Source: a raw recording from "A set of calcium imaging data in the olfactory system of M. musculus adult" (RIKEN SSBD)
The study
Two-photon GCaMP imaging in living mice of sensory neurons, their axon terminals in glomeruli, and mitral/tufted (M/T) cells, comparing activity during nasal airflow and during odors at several dilutions.

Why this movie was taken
It is one trial of a concentration series with octylamine, 'Pna' (probably phenethylamine) and blank trials, made to compare responses across odors and dilutions. Here the odor is Pna 1:900 (read from the file label). The mouse is tracheotomized, with artificial sniffing, one cycle per 0.6 s (inferred). GCaMP3 brightens as calcium rises; the signal is assigned to M/T cells, probably dendrites in glomeruli (inferred). Both panels show the same 509 x 24 µm strip. Top: fluorescence in gray, lightly smoothed. Bottom: dF/F against the mean of 48-53 s, 4 µm blur: black no change, red +30%, yellow +80%, white +150% or more, blue -25%, cyan -50%. There are 207 frames, 0.106 s apart, each the mean of 3 scans, covering 48.0-69.8 s of a 73 s recording. Odor onset is not recorded; about 55 s is inferred from other trials. Motion, bleaching and detector offset are uncorrected; faint red or blue patches may be noise.

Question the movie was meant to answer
Does fluorescence in this strip change around the presumed odor period, and if so where, when, in which direction and for how long?

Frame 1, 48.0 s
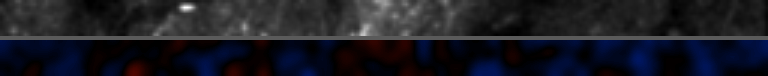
Mitral and tufted cells, the output neurons of the olfactory bulb, are probably being filmed here where their apical dendrites branch inside glomeruli. Each glomerulus collects axons from sensory neurons sharing one odorant receptor; their glutamate depolarizes the dendritic tufts, while periglomerular and other interneurons inhibit both the terminals and the tufts. Calcium enters M/T cells through voltage-gated channels and NMDA receptors, so brighter GCaMP3 reports excitation, and dimming can report loss of ongoing firing. GCaMP3 is slow and insensitive to single spikes. Because sensory neurons in other work also respond to the pressure of airflow, artificial sniffing at about 1.7 Hz may itself drive these cells before any odor arrives. The trial asks which glomeruli Pna at 1:900 excites or suppresses above that background.

For now the network appears to be at rest or in its airflow-driven baseline: dF/F holds only weak, scattered rises and dips, with no whole glomerulus active, and these are within what noise could produce. Resting fluorescence is uneven, with a brighter patch of fine processes mid-strip that is probably glomerular neuropil, darker gaps, and one compact, very bright spot, perhaps a strongly labelled or unhealthy process. Its brightness alone does not mean activity, since dF/F there is near baseline.

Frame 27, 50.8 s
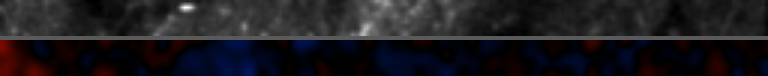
The M/T network is in its pre-odor baseline, but it is not silent: it fluctuates once per artificial sniff. dF/F across most of the strip rises and falls every 0.6 s, with mid-strip peaks at 48.1, 48.7, 49.4, 49.9 and 50.5 s and troughs between them. The bright mid-strip neuropil swings most, by about 8% either side of baseline, against 3-4% in most other regions. Independent pixel noise would not line up over hundreds of micrometres, so this replaces my earlier reading of noise.

Airflow is the likely driver. In other work, airflow-evoked firing of sensory neurons contributes to a basal activity that differs between glomeruli (PMC13116878). The speed is no objection, since GCaMP3 signals in beating heart cells fell within about 0.2 s (PMC4630588). Sideways movement at this rhythm is only hundredths of a micrometre, too little to explain it, although sniff-linked movement in depth is harder to exclude. No glomerulus holds a rise or a dip beyond one sniff. By 50.8 s only weak patches remain, one at the end of the strip, where the sniff peak arrives slightly later than mid-strip.

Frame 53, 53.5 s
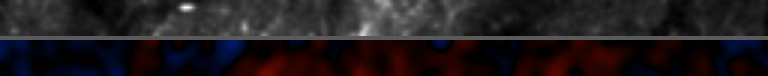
The M/T network still shows no odor response, as expected before the presumed onset near 55 s, but its sniff rhythm continues without a missed cycle. Mid-strip dF/F peaks at about +5% at 51.2, 51.7, 52.3, 53.0 and 53.5 s, and falls to about -10% between. The cycle is 0.6 s, the artificial sniff.

The glomeruli do not all follow the sniff at the same phase. The mid-strip neuropil leads, tissue beyond it follows within about 0.05 s, and the region at the far end near the compact bright spot's side lags by about 0.1 s, roughly 60 degrees of the cycle. Both amplitude and timing change at the borders of the bright neuropil. That suits airflow-driven sensory input reaching each glomerulus with its own strength and delay better than one movement of the whole field, though uneven movement in depth remains possible. Any Pna response must outlast or exceed this background.

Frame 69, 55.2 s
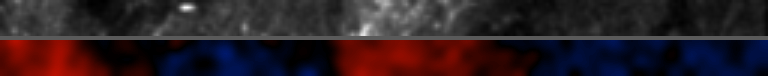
M/T dendrites in two separate regions have probably begun responding to the stimulus, close to the presumed onset near 55 s. Until 55.1 s the strip kept its sniff rhythm, with mid-strip peaks near +5% and troughs near -9%. Then, within a single 0.1 s step, dF/F climbs from that trough to about +15% in the mid-strip neuropil and to about +17% in another region at one end of the strip, already beyond any pre-odor sniff. The mid-strip response spans about 110 µm and the end region at least 70 µm, about the size of glomeruli, and the mid-strip rise has a sharp edge on one side.

Unlike the sniff-linked fluctuation, this rise is selective: tissue between and beyond the two regions stays slightly below baseline. That argues against whole-field movement and suits glomeruli whose sensory neurons carry Pna-sensitive receptors, releasing glutamate onto their tufts. The neighbours' dips are within background, so they do not establish lateral inhibition. Persistence beyond a sniff remains to be seen.

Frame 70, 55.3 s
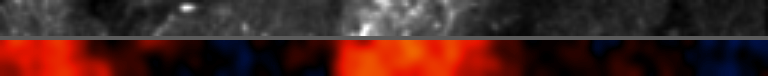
Glutamate drive onto M/T tufts in the two responding regions is probably still building, because calcium climbs steeply in both within a single 0.1 s step. The mid-strip neuropil goes from about +15% to +38% dF/F, and the region at the strip's end from about +17% to +29%. The mid-strip response keeps its sharp border, while its weaker flank on the other side fills in. Its fine processes brighten in place, so calcium entry explains this better than sideways tissue shift.

Part of this step is shared: most tissue between and beyond the regions returns from slightly below baseline to around it, as it does on the rising phase of any sniff, so the dips there give no sign of sustained lateral inhibition. The responding glomeruli gain far more than that. In other work, external tufted cells excited by sensory neurons in turn excite mitral cells (PMC6709216), which may help here, but slow GCaMP3 catching up with one sniff's input could also produce the climb.

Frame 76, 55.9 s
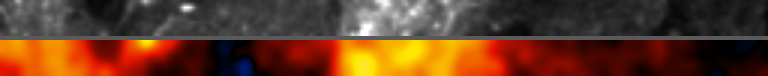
Glomerular excitation is now building in steps, one per artificial sniff. Mid-strip tufts peak near +48% dF/F at 55.4 s, sag to about +33% by 55.6 s, then climb to about +70% by 55.9 s. The region at the strip's end peaks about 0.1 s later, eases to +35% at 55.7 s and regains about +50%. The two climbs are about 0.55 s apart, close to the 0.6 s cycle, so each inhalation probably releases a fresh pulse of glutamate before GCaMP3 signal from the last decays. A blank trial of this series also excites the mid-strip at this time, less than half as strongly, so stimulus-linked airflow or odor traces may supply part of its response; the end region stays almost flat there.

A third, smaller focus joins at 55.4 s beside the end region, its core reaching about +80% by 55.9 s. Its signal spreads along a faint oblique process, suggesting a dendrite or the edge of another glomerulus, although dim baseline inflates dF/F there. Tissue beyond the mid-strip also reaches about +12%, more than any pre-odor sniff produced there, so it may be starting a weak response. Excitation has outlasted one sniff.

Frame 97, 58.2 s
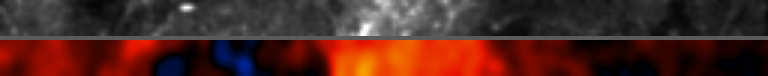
The M/T tufts are now separating by response kinetics, all still pulsing with the sniff. The mid-strip glomerulus holds up: its peaks at 55.9, 56.6, 57.1 and 57.7 s fall only from about +69% to +64%, with troughs of +35-40% between. Peaks 0.6 s apart suit one glutamate pulse per inhalation.

The end region instead fades, its sniff peaks dropping from about +54% to +33% by 57.8 s. The focus beside it peaks later, at 56.6 s, and then also weakens. Because the mid-strip holds up, odor removal alone does not explain this easily; receptor adaptation or GABAergic presynaptic inhibition are possible causes, as is lower receptor affinity if the odor is thinning. Tissue beyond the mid-strip does the opposite, its sniff peaks growing from about +15% to +20%, and its signal drops off at a dark gap, which suggests another, slowly recruited glomerulus.

A narrow patch between the end and mid-strip regions never joins in. Its core, around one fine bright spot, sinks about 10% below baseline. In a blank trial this same tissue is excited, so Pna may suppress it, perhaps through interneurons.

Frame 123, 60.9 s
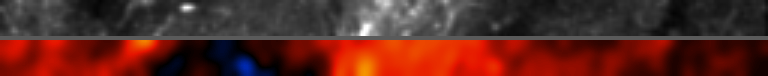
Sensory drive still reaches the mid-strip tufts once per sniff about 6 s after the presumed onset, though their response is slowly weakening. Peaks at 58.4, 58.9, 59.5, 60.2 and 60.7 s decline from about +60% to +52%, and the troughs between them from about +31% to +27%. Adaptation or presynaptic inhibition could explain the decline.

The end region has nearly stopped fading, with sniff peaks of +25-30%, and the focus beside it pulses between about +20% and +40%, so their earlier decline was partial. Different glomeruli may therefore settle at different steady levels of drive.

Tissue beyond the mid-strip keeps pulsing to about +20%, highest at +24% at 59.5 s. It has stayed above its pre-odor range for several seconds and stops at a dark gap, so a weak, slowly recruited glomerulus is now more likely than background.

The narrow dimmed patch keeps its core 10-15% below baseline through every sniff, including the strongest one. That favours local suppression during the stimulus, since sniff-by-sniff movement would not hold it down.

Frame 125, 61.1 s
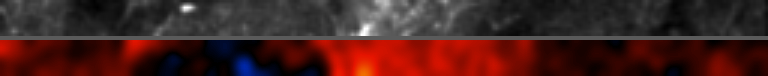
The M/T tufts are in the falling phase of one sniff, with no new odor event. From 60.9 to 61.1 s, mid-strip dF/F slips from about +39% to +26%, the end region from about +22% to +11%, and its neighbouring focus from about +38% to +22%. This returns the mid-strip to its 60.5 s level, 0.6 s earlier, as expected if glutamate release lapses between sniffs.

Tissue beyond the mid-strip falls too, from about +15% to +7%, so the lapse is common to all responding regions. Halving in 0.2 s is within what GCaMP3 can follow: in beating heart cells its signal fell with a decay time of about 0.2 s (PMC4630588). What remains selective is the mid-strip level, still sharply bounded and strongest along its brightest process, suggesting that residual calcium or continuing drive outlasts each sniff there.

The narrow dimmed patch keeps its core more than 10% below baseline and does not follow the shared fall, so its cause is separate from that fluctuation.

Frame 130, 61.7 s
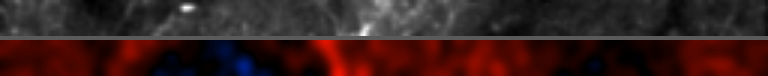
Mid-strip tufts receive one more sniff-locked pulse of glutamate, but the weakest since the response began. dF/F jumps from about +26% at 61.1 s to +42% at 61.3 s, 0.6 s after the +52% peak at 60.7 s, then falls to about +12% by 61.7 s, below every earlier trough of the response. The end region, which crests about 0.1 s later at +18%, and the tissue beyond the mid-strip weaken with it. Odor removal would explain a loss in all of them at once better than separate adaptation would.

As they fade, a different region switches on. Past the dark gap at the strip's opposite end, tissue that had pulsed to only about +9% rises to about +22% at 61.3 s and is still near +11% at 61.7 s. A 1:8100 trial of the same odor shows this rise at the same time and a blank trial does not. It is probably an off response, perhaps release from inhibition; in other work, largely different ensembles of the mouse bulb respond during and after odor (PMC13066794).

The dimmed patch keeps its core below baseline, but its margins shrink near 61.3 s, as if its suppression is easing.

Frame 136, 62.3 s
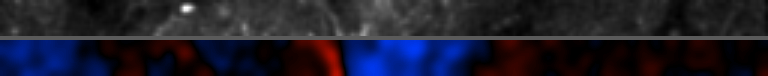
M/T tufts in the two strongly excited regions now drop below their pre-odor baseline, as if excitation is giving way to suppression. Between 61.7 and 62.3 s, mid-strip dF/F slides from about +12% to -15%, with its brightest neuropil near -22%, and the end region goes from about +9% to -10%. Around 61.9-62.0 s, tissue between and beyond them is mildly raised, so a whole-field dimming does not explain this. Glomerular interneurons inhibiting tufts or sensory terminals, spike-triggered afterhyperpolarization, or loss of airflow-driven firing could all do so. A blank trial also leaves the mid-strip below baseline at this time, so its undershoot need not be specific to Pna.

A curved process along the mid-strip border stays near +25% while its neighbour dims. It belongs more probably to another, still active cell than to a displaced structure, since the strip has shifted sideways by only about 0.1 µm.

The formerly dimmed patch rises to about +10% by 62.0 s, then returns to baseline. Its recovery just as excitation ends supports suppression tied to the stimulus, followed by a brief rebound. The off response past the dark gap fades over the same half second.

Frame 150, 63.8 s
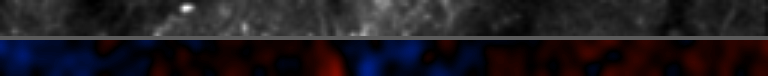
M/T tufts in the two strongly excited regions remain below their pre-odor baseline for more than a second, so the drop is a lasting undershoot and not one sniff's trough. The mid-strip reaches its lowest level at 62.9 s, about -19% on average and -27% in its brightest neuropil. Sniff peaks ride on this undershoot at 62.6, 63.1 and 63.8 s and climb from about -12% to -4%, so airflow still drives these tufts and their baseline is beginning to recover. The end region follows at about -5 to -12%, again cresting about 0.1 s later.

Restriction to previously excited regions suggests glomerulus-specific suppression: GABA from periglomerular cells, afterhyperpolarization, or adapted sensory neurons that respond less to airflow. Bleaching alone would not spare the neighbours. A blank trial shows a comparable mid-strip undershoot, so the suppression may follow any strong drive there and not Pna alone.

The curved border process stays raised, declining from about +19% to +10% with small sniff steps. A gradual decay in a fixed outline fits calcium clearing from a separate dendrite better than displacement, for which sideways movement is far too small.

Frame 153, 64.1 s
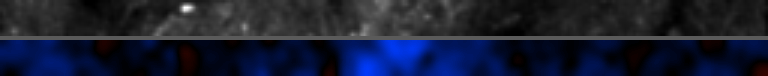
M/T tufts in the mid-strip glomerulus fall into the next trough of their sniff cycle while their undershoot slowly lifts. Within 0.3 s, mid-strip dF/F drops from about -4% to -16%, yet this trough is slightly shallower than those at 62.9 s (-19%) and 63.5 s (-17%). Tissue beyond it falls at the same time from about +3% to -3%, as in any pre-odor sniff. Glomerulus-specific suppression is therefore probably persisting but weakening, with airflow drive still modulating the tufts on top of it.

The end region also dips, to about -8%, though its neighbours now dim too, making its undershoot less distinct.

The curved process along the mid-strip border loses its remaining signal, from about +10% to baseline, about two seconds after the mid-strip itself fell. This suits calcium clearing from a separate dendrite.

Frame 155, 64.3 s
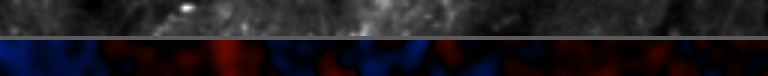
M/T tufts in the mid-strip glomerulus are lifted by the next artificial sniff, and the peak now comes close to their pre-odor baseline. Their dF/F rises from about -16% at 64.1 s to -10%, then to about -3% by 64.3 s, with patches reaching baseline. Peaks at 63.1, 63.8 and now 64.3 s are spaced at the 0.6 s cycle and each is a little higher than the one before.

Part of this gain is shared: tissue on both sides moves from slightly below to slightly above baseline. The mid-strip gains more, as it did before odor, so airflow-driven glutamate is probably reaching its tufts again as inhibition wanes. The end region is still near -6%, partly because its sniff peak comes about 0.1 s later.

The curved border process returns only to about +5%, within a sniff's fluctuation. A narrow patch near the compact bright spot, part of the one that dimmed during the stimulus, reaches just over +10%, too briefly to call a response.

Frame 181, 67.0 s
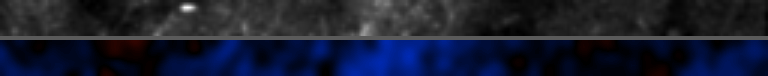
M/T tufts in the mid-strip glomerulus leave their post-odor undershoot and return to the sniff-linked background. Sniff peaks there climb from about -3% at 64.3 s to +2 or +3% at 64.9, 65.6, 66.1 and 66.7 s. Averaged over each sniff the region settles about 3-5% below its pre-odor level, as little as slow bleaching or drift could produce. The dips at 64.7, 65.2 and 67.0 s, to about -12%, are ordinary sniff troughs shared weakly by most of the strip, much like those before odor.

Sustained inhibition therefore no longer holds these tufts down, so interneuron inhibition has waned, airflow drive has recovered, or both. The earlier undershoot differed because even its sniff peaks stayed below baseline; that is what marks it as more than background.

The end region is also back in rhythm. Its peaks of about +5%, as at 65.7 s, come about 0.1 s after the mid-strip peaks, so it can look raised alone for a moment; that is its usual phase and no renewed Pna response. The curved border process stays at baseline.

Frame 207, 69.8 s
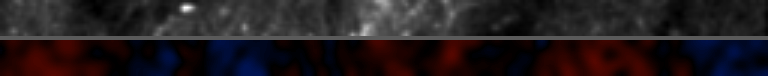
The M/T network has settled back into its airflow-linked background, with no sustained Pna response left. Mid-strip tufts pulse once per 0.6 s sniff, with peaks near +3 to +5% at 67.4, 67.9, 68.5 and 69.8 s, a smaller one at 69.2 s, and troughs near -11%. Their swing is as large as before odor, so airflow drive to this glomerulus has recovered.

The end region again follows the mid-strip by about 0.1 s, the same phase difference as before odor, and its peaks of +4 to +7% are at least as large as then. Regional timing that survives a strong stimulus suggests that each glomerulus has its own fixed delay to airflow, although tissue moving unevenly in depth could imitate it. Tissue between the two regions and past the dark gap now sits a few percent low, which drift or bleaching could explain.

No undershoot remains in either excited region. The clearest stimulus effect remains glomerular excitation from about 55.2 to 61.7 s, strongest mid-strip, followed by the undershoot of about two to three seconds in the same regions.

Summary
Mitral/tufted (M/T) cells probably extend the labelled dendrites here into glomeruli, where sensory axons sharing one receptor excite them with glutamate and interneurons inhibit them. GCaMP3 reports the resulting calcium with some delay. Before odor (48.0-55.1 s), the network fluctuated once per 0.6 s artificial sniff, by about 8% either side of baseline mid-strip and 3-4% in most other regions, compatible with airflow drive.

By 55.2 s, two regions of roughly glomerular size, mid-strip and at one end, were excited together, and a small focus beside the end region joined at 55.4 s. Mid-strip tufts climbed in sniff steps to about +70% by 55.9 s and pulsed with every sniff, peaks waning to about +52% at 60.7 s. The end region faded sooner, and tissue beyond the mid-strip was recruited slowly to about +20%. As all of these fell at 61.3-61.7 s, a region past a dark gap at the opposite end rose briefly to +22%. The two main regions then stayed below baseline at about 62-64 s, recovering to the sniff-linked background by about 65 s.

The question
Yes for the strip, only partly for Pna. Fluorescence rises at 55.2 s in the mid-strip and end regions and the increase lasts about 6.5 s, with a weaker, slower rise beyond the mid-strip. A decrease follows in the two main regions, deepest at 62.9 s (-19% mid-strip). The blank trial also excites the mid-strip at this time, to about +36% against +69%, and leaves a similar undershoot there. Part of the mid-strip rise and its undershoot may therefore come from stimulus-linked airflow or odor traces. The end region, its focus and the tissue beyond the mid-strip hardly respond in the blank but do respond to Pna at 1:8100, so these are the more odor-specific responses. The end region was larger at 1:8100 (+74%) than at 1:900 (+54%), so these two trials show no simple rise with concentration. Unrecorded odor timing and single trials limit the attribution.

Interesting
1. Response duration differs between regions: sniff peaks mid-strip fall by about a quarter from 55.9 to 60.7 s while those at the end region fall by half, and the 1:8100 trial also shows the end region fading more. Receptor affinity, adaptation or presynaptic inhibition could differ between glomeruli. Fairly sure of the difference, unsure of the cause. Test with repeats across dilutions, sensory-terminal imaging and GABA-B blockade.

2. Two signs of inhibition appear. The narrow patch between the regions is about 10% below baseline in its core during the stimulus but excited in the blank, and the region past the dark gap rises only as excitation elsewhere ends, in both Pna trials and not in the blank. Distinct off responses are known in the mouse bulb (PMC13066794). Moderate confidence. Test with repeats, recorded odor timing and GABA blockers.

3. The end region follows each sniff about 0.1 s after the mid-strip, before and after odor and in all five trials examined, with borders that match the neuropil. Glomeruli may follow airflow at their own phases. Moderate confidence, since sideways movement is negligible but depth movement is untested. Test with a recorded sniff signal, a calcium-insensitive marker, naris occlusion and changed sniff rates.

